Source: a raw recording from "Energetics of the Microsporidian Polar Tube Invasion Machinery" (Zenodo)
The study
The authors filmed live spores of the microsporidian Anncaliia algerae in a polar tube firing (germination) assay, in media containing 0, 0.5, 1, 2, 3 or 4% methylcellulose, which raises the viscosity of the medium. The work concerns the energetics of the polar tube, the spore's invasion machinery.

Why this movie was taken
It is one of many single-spore recordings, collected to compare firing across viscosities. This is spore 9 of the 0% control. There is one greyscale channel of transmitted light (exact contrast method uncertain) and no fluorescent marker; brightness reflects refraction and focus. There are 106 frames, 7.59 ms apart (about 132 per second), 0 to 0.80 s. Time 0 is only the clip start; the germination trigger, its timing and the temperature are unknown. The field is 7.6 by 55.8 µm, at 0.0762 µm per pixel. The spore starts at the bottom. According to the file name the strip was digitally straightened, presumably along the tube path, so true tube curvature is not shown and nearby objects may be distorted. All frames are kept, lightly smoothed, enlarged twofold and contrast-adjusted to boost faint detail near background.

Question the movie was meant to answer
Without added methylcellulose, does this spore fire its polar tube during the clip, and if so, when, how fast and how far does the tube extend?

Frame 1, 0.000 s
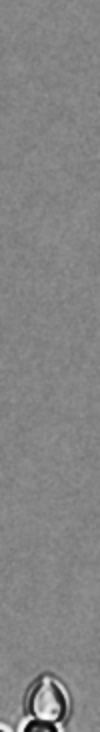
An *Anncaliia algerae* spore is a dormant, walled infectious cell built around a single-use injection device. From other work, a chitin-rich wall with a proteinaceous outer coat encloses the infectious sporoplasm and its nuclei, a posterior vacuole, layered polaroplast membranes, and a polar tube that is anchored at the thinner apical wall and coiled inside the spore. On germination, the spore is thought to build up osmotic pressure; the apex ruptures, and the tube shoots out, probably everting like a glove finger turned inside out. Sporoplasm then squeezes through this roughly 100 nm conduit, into a host if one is in reach. Moving the tube and its contents costs energy against viscous drag, both in the surrounding medium and within the tube and spore. Varying methylcellulose tests the external part of that cost; this spore is a no-methylcellulose control.

The spore has not visibly fired: its wall is a closed, refractile outline, tapered toward the empty medium, and no tube crosses the fluid ahead, even in the close-up. The taper probably marks the apical pole, though straightening could exaggerate it. The coils are unresolved, so internal priming could already be under way. A dark, refractile body abuts the opposite end, possibly another spore.

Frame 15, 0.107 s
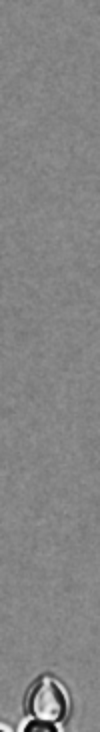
The spore stays unfired through the first 0.107 s, with its wall holding back whatever pressure it has built. Its outline keeps the same size and taper, the apex stays closed, and the small dark spot in the rear half of the interior does not move, so there is no visible swelling, rupture or rearrangement of contents. No tube crosses the medium ahead.

The wait is informative because, in other work, *A. algerae* tubes can move at over 100 µm/s once released, so a tube fired early in this interval could already be many micrometres long. Firing is also irreversible, so an extended tube should persist rather than slip between frames. The spore is therefore either still dormant or primed, with pressure or apical weakening developing too subtly to resolve here. A stiff wall could hide a pressure rise, so the unchanged shape does not separate the two.

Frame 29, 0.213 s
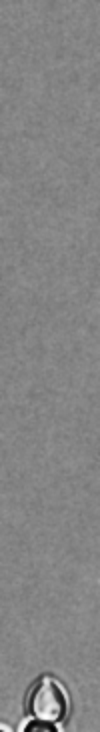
The spore still has not fired at 0.213 s: its outline, tapered apex and internal dark spot hold their positions, and no tube enters the medium ahead. Even a tube moving at 100 µm/s, the conservative speed mentioned earlier, would cover about 10 µm in this interval, several spore lengths, so a sustained discharge along this path should have shown.

A small bright point sits at the apex throughout, without growing or moving outward. It is therefore not an emerging tube tip; it may mark the thin apical wall and the anchoring disc beneath it, although refraction at a narrow tip could look the same. If the spore is already primed, its apical wall is still bearing the load. The steady contrast of the contents also gives no sign of sporoplasm or vacuole moving forward, but gradual water entry or membrane changes in the polaroplast could go unseen.

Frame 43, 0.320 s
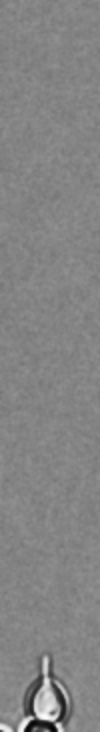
The spore begins firing between 0.267 and 0.282 s: its apical wall gives way and the polar tube emerges as a short bright stub through the broken dark rim. The tube leaves exactly where the bright apical point sat, strengthening the case that this marks the thin wall and tube anchor. By 0.320 s it reaches about 1.5 µm beyond the apex, advancing at about 25 µm/s once the stub is out.

The spore also changes just before it fires. Steady until about 0.21 s, its bright outer rim then loses roughly a fifth of its contrast by 0.267 s, while the interior brightens slightly. A neighbouring body dims much less, so the spore is probably losing refractility, perhaps as water enters and dilutes its contents; a small focus shift could contribute. In other work, water uptake and swelling of polaroplast and vacuole precede rupture of the thin apex (PMC10381864).

The 100 µm/s I earlier called conservative is too fast for this opening phase. The slow start could reflect resistance at the ruptured wall or in the still-coiled tube, whereas drag from the medium on so short a tube is probably small. Eversion is the likely mechanism, but the frames cannot distinguish it from the tube sliding out.

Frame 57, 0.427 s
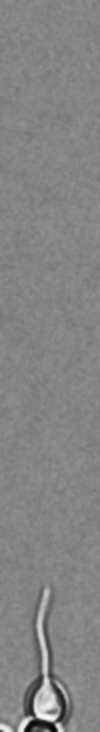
The spore is now discharging its polar tube faster, from about 35 µm/s early in the interval to roughly 70 µm/s at the end, leaving about 6.5 µm outside. The acceleration comes even as more tube meets the medium, so external drag is not yet setting the pace. Release of resistance at the apex or among the coils could explain it, though neither is visible.

The tube's bend tells us how it grows. The tip changes direction near 0.39 s, and the resulting curve then stays about the same distance from the spore while new tube appears beyond it. A rigid tube sliding out would carry its bend forward, so this favours eversion, with material delivered through the tube and added at the tip, and revises my earlier view that the frames could not distinguish the two. Straightening may alter the bend's shape, but a fixed transformation would not hold it still.

Inside the spore, the small rear dark spot widens into a short band by 0.427 s, so the contents are now rearranging, although coils, vacuole and membranes cannot be told apart. The spore body shows no clear shrinkage, and cargo passage remains unresolved.

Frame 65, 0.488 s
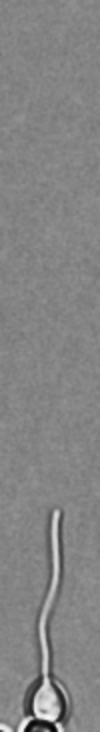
The spore keeps everting its polar tube at about 95-100 µm/s on average, nearly doubling the straight-line reach from about 6.5 to 13 µm beyond the apex. Advances between frames are uneven, roughly 50 to 180 µm/s, but shifts in tip sharpness make brief pauses or surges uncertain.

The first bend stays put, and a second, formed behind the tip near 0.45 s, also roughly holds its position while straighter tube is added beyond it. This strengthens the case for eversion: the outer sleeve stands nearly still while inner tube probably runs through it to the tip.

My earlier reasoning about external drag therefore needs correcting: a stationary sleeve adds little drag as it lengthens, so acceleration alone does not show that the medium is unimportant. Internal sliding friction should grow with length, yet driving pressure still sustains fast extension.

The spore's outline is not clearly smaller, but its contents are moving. The rear dark band bends into a crescent near 0.457 s and then breaks up into faint spots by 0.488 s, perhaps as coils or membranes are drawn forward, although focus could contribute.

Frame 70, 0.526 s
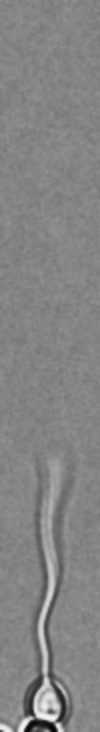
The spore keeps everting its tube at roughly 100 µm/s, carrying the tip from about 13 to 16.5-17 µm beyond the apex. The previous speed is therefore roughly sustained, although the blurred tip makes the frame-to-frame rates unreliable.

The distal tube now also swings out of the focal plane. From 0.510 s, segments that had been sharp broaden, dim and then show paired bands, which reflects defocus rather than swelling or cargo. By 0.526 s, the distal stretch appears some 0.6-0.7 µm to one side and the second bend about 0.3 µm, while the bend nearest the spore moves only about 0.1 µm. I therefore need to limit my stationary-sleeve claim to the tube closest to the spore: the rest is flexible and meets some drag as it sweeps sideways. Thrust at the everting tip, or flow in the medium, could bend it.

Inside the spore, dark detail returns in the rear half and becomes ring-like while the wall stays sharp. Coils, membranes or the vacuole are probably shifting as tube leaves, but none can be identified.

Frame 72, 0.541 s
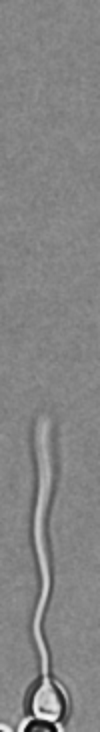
The spore is now everting its polar tube at about 200 µm/s, roughly twice the earlier pace, carrying the tip from about 16.5-17 to nearly 20 µm beyond the apex. Blur may have hidden some of the earlier tip, so part of this jump could be catch-up in visibility. Still, there is no sign that internal friction is yet slowing the longer tube.

The established bends, now three, stay at the same distances from the spore while new tube appears beyond them, again favouring growth at the tip. Yet the bends also shift sideways together, by about 0.4 µm near the spore and more farther out, while the spore barely moves. I should therefore correct my claim that the proximal sleeve is stationary: it is fixed lengthwise but pivots near the apex, probably pushed by tip thrust or flow. The distal tube sharpens as it swings back toward focus.

Inside, the ring-like detail gives way to a short dark band near the rear, perhaps a shifting vacuole boundary or remaining coils.

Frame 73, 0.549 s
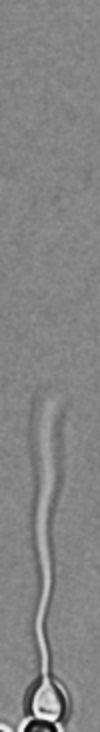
The spore keeps everting its polar tube at about 200 µm/s, lengthening its straight-line reach from nearly 20 to about 21.5 µm beyond the apex in a single 7.6 ms step. A second step at this pace makes it less likely that the previous jump was only a hidden tip coming back into view, although the faint tip still leaves the rate uncertain. Whatever friction the longer tube adds is still being met by the driving pressure.

The three bends keep their distances from the spore while the tube pivots sideways, by about 0.1 µm at the nearest bend and 0.3 µm at the third, again pointing to tip growth with a lengthwise-fixed sleeve. The middle stretch also dims and broadens, so it is probably moving out of focus rather than swelling with sporoplasm; its return toward focus was brief. The newest tube leans to one side, perhaps starting another bend.

The spore's size and its dark rear band are essentially unchanged.

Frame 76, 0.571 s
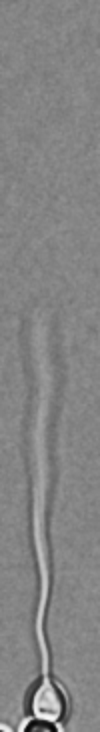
The spore is everting its polar tube faster still, at about 270-280 µm/s, extending its reach from about 21.5 to 27.5 µm beyond the apex. Three steps in a row, each about 1.9-2.3 µm, make this real extension rather than a hidden tip returning to view, though its faint end limits precision. If the sleeve stays fixed lengthwise, geometry requires the uneverted tube inside to run forward at about twice the tip speed. Driving pressure is therefore still overcoming sliding friction, perhaps helped as fewer coils remain to unwind.

The two bends nearest the spore hold their distances. The lean I noted at the tip seems to have become a bend about 19 µm out, and tube now extends well beyond it, again supporting tip growth. The middle stretch sways one way, then back, while sharpening toward focus, so "pivoting" was too simple: the sleeve also flexes, and gentler bends partly straighten.

The spore has not clearly shrunk and keeps its dark rear band, while cargo remains unresolved.

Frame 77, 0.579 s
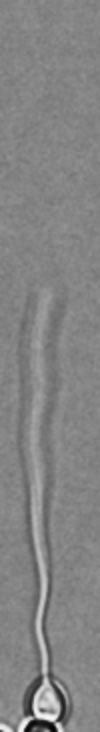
The spore is still everting its polar tube, carrying the visible tip from about 27.5 to a little over 29 µm beyond the apex, or roughly 240 µm/s. This may be the first easing from 270-280 µm/s, but on such a blurred tip one step cannot show that friction or falling pressure is slowing it.

The two bends nearest the spore keep their distances, while the stretch 16-21 µm out sweeps sideways by roughly 0.5 µm and the distal kinks merge into a broad bow. I should therefore stop using the bend at about 19 µm as evidence for tip growth: distal bends are flexible and transient, and only the proximal ones are dependable markers. That sweep, at some 60 µm/s, means the sleeve does meet external drag, probably as tip thrust or flow bends it. Much of the distal tube is out of focus, so its width says nothing about cargo.

The spore's size and rear dark band show no clear change.

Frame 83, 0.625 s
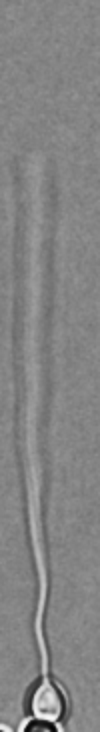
The spore first surges, then slows its polar tube: visible reach grows from a little over 29 to about 39.5 µm beyond the apex. The first step, to 0.587 s, is as fast as any in the firing, near 300 µm/s, so the easing I suspected a moment ago had not yet begun. From 0.587 s the pace drops to about 200-210 µm/s and stays there, although single-step rates on the faint tip scatter widely. Rising sliding friction along the longer tube, or falling spore pressure, would produce this slowing. Tilt is an alternative: the tube blurs progressively toward its free end, suggesting it points out of the focal plane, so the reach underestimates true length and perhaps true speed.

The two bends nearest the spore still sit about 4 and 7 µm from the apex despite 10 µm of new extension, supporting tip growth from a lengthwise-fixed sleeve. The distal bow largely straightens, confirming that this part is flexible.

The spore's outline and dark rear band remain essentially unchanged. The broad distal bands reflect defocus, so they give no evidence of sporoplasm passing through.

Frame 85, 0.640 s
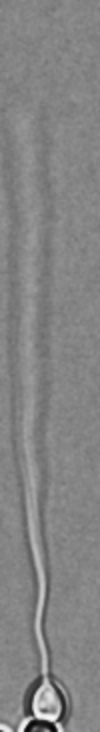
The spore is still everting its polar tube, extending its visible reach from about 40 to 43.5 µm beyond the apex, roughly 220 µm/s. That matches the previous average, so the slowing has not deepened. Friction that kept rising with length should reduce the pace further unless it is offset, perhaps by fewer coils left to unwind, although two steps on such a faint tip are a weak test. With only about 8 µm of field left ahead, the tube may leave view before firing ends, hiding its final length.

The two proximal bends remain about 4 and 7 µm from the apex, still consistent with growth at the tip. Farther out, the sleeve drifts sideways by about 0.2 µm and the free end leans up to twice that or more, so it continues to flex under tip thrust or flow. Paired bands reach slightly nearer the spore, probably as more tube tilts out of focus, not as sporoplasm enters.

The spore's size and rear band are unchanged.

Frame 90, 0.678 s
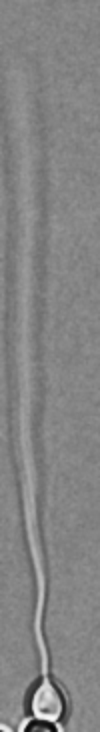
The spore's polar tube eversion is slowing sharply: visible reach grows only from about 43 to 46 µm beyond the apex, averaging roughly 80 µm/s against 220 µm/s before. The change sets in near 0.648 s and deepens, with about two thirds of the gain made before 0.663 s and roughly 60 µm/s or less after it. Firing may be nearing its end, through exhaustion of uneverted tube, falling spore pressure or accumulated sliding friction. Yet the faint free end could also be tilting farther out of focus, so its true length may still be growing faster than it appears. My warning that the tip would soon leave view now looks less pressing.

The proximal bends stay about 4 and 6.5 µm from the apex, while the distal sleeve sways by roughly 0.4 µm and returns, showing that it remains flexible. Inside the spore, which is not clearly smaller, the rear dark band persists and spreads a little, so the contents are not clearing; it may be a vacuole boundary or remaining membranes, but focus could contribute. Sporoplasm passage is still not resolved.

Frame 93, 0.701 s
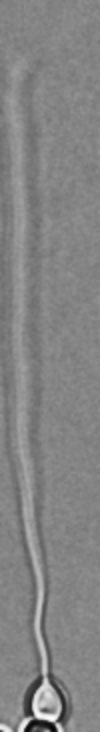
The spore's polar tube is now extending only slowly: visible reach gains about 0.5-1 µm over 23 ms, ending about 47 µm beyond the apex. That is some 20-45 µm/s, against about 80 µm/s in the last interval, and part of it may be the faint tip sharpening. The distal sleeve narrows and sharpens, so it is probably moving back toward focus. This weakens my earlier idea that growth was hidden by increasing defocus, although the end now leans to one side, so some growth could be directed sideways or in depth.

A slowdown this deep, some 0.4 s after firing began, would probably mean that little uneverted tube remains or that pressure barely overcomes resistance. The distal sleeve still sways sideways by about 0.5 µm while the proximal bends stay put. The spore is not clearly smaller, and its rear dark patch persists, so its contents show no sign of clearing. No sporoplasm droplet is visible at the tip.

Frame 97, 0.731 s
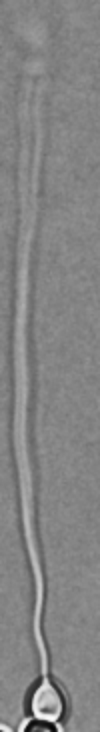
The spore's polar tube now kinks near its end, and its visible front moves on past the kink. The sharp sleeve ends in a bright knob that stays about 46-46.5 µm from the apex. At 0.709 s a faint extension leans away beyond it, and from 0.716 s this appears as a diffuse patch, its centre moving from about 2.0 to 2.3 µm past the knob as its distance from the spore grows at roughly 50 µm/s. The sleeve's dark edges run on beside the patch at 0.716-0.724 s.

The patch is therefore more probably a final tube segment bent steeply in depth and still being everted than material leaving an open tip. In two other no-methylcellulose spores from this experiment, a bright knob with a blurred patch beyond it came into focus as bent tube that went on lengthening. Sporoplasm at an open end remains possible. The stall of the knob alone does not show that eversion has ended.

The free sleeve sweeps more than 1 µm sideways and passes through focus, so its final paired bands are optical. The proximal bends stay put. The spore shows no clear shrinkage and keeps its rear dark patch.

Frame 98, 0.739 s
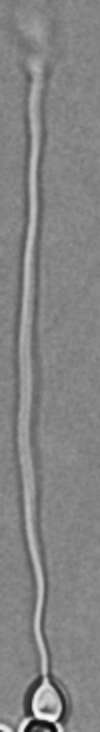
The spore's polar tube keeps its kink, with the knob still about 46-46.5 µm from the apex, while the blurred end beyond it moves on a little and becomes clearer. The patch now trails back almost to the knob and reaches some 3.5-4 µm past it, its centre advancing about 0.4 µm, so forward movement continues at roughly 60 µm/s.

The distal sleeve has swung back into focus, its paired bands merging into one sharp line right up to the knob, yet the patch stays broad and diffuse. A final segment bending steeply in depth would stay blurred in this way, and its near-continuity with the knob fits that better than free contents; outflow from an open end is not excluded. The patch has no rounded boundary, so I would not call it a sporoplasm droplet.

The middle sleeve sways about 0.4 µm sideways while the proximal bends hold, so the flexible tube keeps moving, perhaps through flow or recoil. The spore keeps its size and rear dark patch, giving no sign of emptying.

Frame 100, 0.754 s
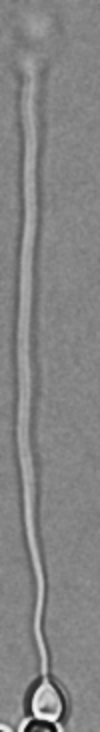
The spore's polar tube shows no further clear lengthening: the knob stays about 46-46.5 µm from the apex, and the diffuse end beyond it slows to a halt, its centre roughly 3 µm past the knob. The link trailing back toward the knob fades, so it should not be read as evidence of spreading outflow.

The knob drifts about 0.5 µm to one side while the patch moves only 0.1-0.3 µm the other way. A tube end bent in depth could swing against the sleeve behind it like this. Released contents carried by local fluid could also part from the tip, since viscosity would quickly stop their forward motion, so cargo release is neither shown nor excluded. The patch shows little growth and no rounded edge to suggest continuing delivery of sporoplasm.

The distal sleeve broadens again into paired bands as it leaves focus, while the proximal bends hold. The spore's size and rear dark patch are unchanged, giving no sign that it is emptying.

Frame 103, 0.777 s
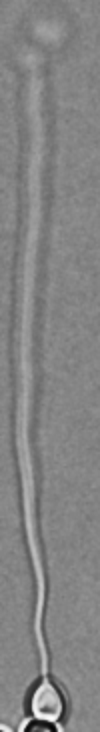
The spore's polar tube shows no clear renewed extension: its knob sits about 47 µm from the apex, within half a micrometre of its earlier place. The patch beyond the knob becomes rounder and gains a dark surround, and drops back by about 0.4 µm, narrowing its lengthwise lead from roughly 3 to 2 µm. This argues against a continuing forward jet of contents.

After 0.762 s, knob, distal sleeve and patch all shift sideways the same way, by about 0.2-0.5 µm. The opposite drift I noted earlier was therefore brief and is poor evidence of separation. The patch is most simply the tube's own end, bent in depth and swinging with the sleeve, although a small mass of sporoplasm held at the opening, or detached material in a shared flow, would look similar. It sharpens as the distal sleeve blurs, so the two probably lie at different depths, and its halo cannot be read as a membrane.

The proximal bends hold, and the spore keeps its size and rear dark patch, so emptying remains unproven.

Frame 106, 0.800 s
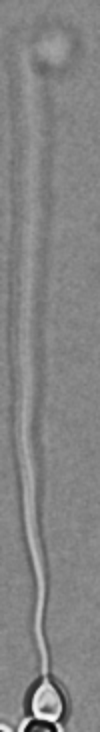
The spore's polar tube shows no clear further lengthening, and the patch at its far end swings around the tip instead of moving away. Over 23 ms it drops back by about 1.3 µm and ends up beside the tube's end, about 2 µm from it and slightly closer than before. That favours something tethered, most simply a bent final tube segment, otherwise sporoplasm held at the opening; detached material in a shared flow is less likely but possible.

The patch is now rounder and ringed by a dark halo, so my earlier objection that it lacks a rounded edge weakens, but defocus could round a bent tube end too. Timing also counts against a droplet: in another no-methylcellulose spore, the tube end kinked and curled, and a strongly refractile body appeared at its tip only about 1.6 s after fast extension ended. This clip ends too soon to show that step, and the spore shows no clear shrinkage or emptying.

The distal sleeve drifts the opposite way and defocuses further, while the proximal bends hold. Overall, this control spore fired at about 0.27-0.28 s, peaked near 280 µm/s and reached about 47 µm in roughly 0.4 s, a minimum length given its bends, tilt and probable bent end. Cargo delivery remains unproven.

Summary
A microsporidian spore stores a coiled polar tube behind a thin apical wall. In other work, water uptake raises internal pressure until the apex ruptures and the tube is driven out (PMC10381864), and sporoplasm then passes through it into a host. This *A. algerae* spore kept a closed apex until it gave way between 0.267 and 0.282 s, but its refractile rim had begun to fade about 50 ms earlier. The tube emerged at about 25 µm/s, accelerated to about 95-100 µm/s by 0.488 s, and peaked near 280 µm/s between 0.549 and 0.587 s. It continued at about 200-220 µm/s to 0.640 s, then slowed sharply, reaching about 47 µm at 0.701 s. The bend nearest the spore stayed within about 0.2-0.3 µm of its place, and the second drifted slightly back toward the spore, while tube was added beyond them, favouring eversion at the tip over a rigid tube sliding out. From 0.709-0.716 s, a blurred patch appeared past a kink at the tube's end, moved forward, halted and then swung around it. It is probably a bent final segment, less likely sporoplasm. Inside the spore, a dark spot rearranged into a rear band from 0.53 s that persisted. No clear shrinkage was seen, so cargo delivery remains unproven.

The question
Yes: without methylcellulose, this spore fires. The movie answers whether and when clearly, and how fast and how far only partly. The apex is closed at 0.000 s and still at 0.267 s; a stub is present by 0.282 s. Frames at 0.488, 0.579 and 0.701 s show the tip about 13, 29 and 47 µm beyond the apex. Active extension therefore lasted about 0.4 s, averaging roughly 110 µm/s. Bends, depth tilt and a blurred tip make 47 µm a minimum length and leave single-step speeds uncertain. If the patch is tube, as seems likely, the true length is several micrometres greater and slow eversion lasted to about 0.75 s. One spore cannot reveal the effect of viscosity.

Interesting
1. The tube accelerates for about 0.3 s while lengthening, then loses most of its speed within about 60 ms. Early resistance may lie at the apex or coils, and the slowdown may mean that little uneverted tube remains. The speed changes are fairly certain, the causes a guess. Three-dimensional tracking of a labelled tube, including the remaining coils, would test this.

2. The spore's bright rim fades before the tube appears and goes on fading through firing, while a neighbouring body changes much less. It could report water entering and diluting the contents, but focus may contribute. I am fairly confident of the timing, less of the cause. Quantitative phase imaging, or a change in the medium's osmolarity, would separate the two.

3. A blurred patch stays near the tube's end without obvious spore emptying. Two other no-methylcellulose spores showed a similar knob and patch that proved to be bent, still-growing tube, and in one of them a droplet emerged only about 1.6 s after fast extension. My confidence in sporoplasm here is low. Nuclear and membrane dyes, with longer volumetric imaging, would show whether nuclei arrive and whether the spore loses volume.

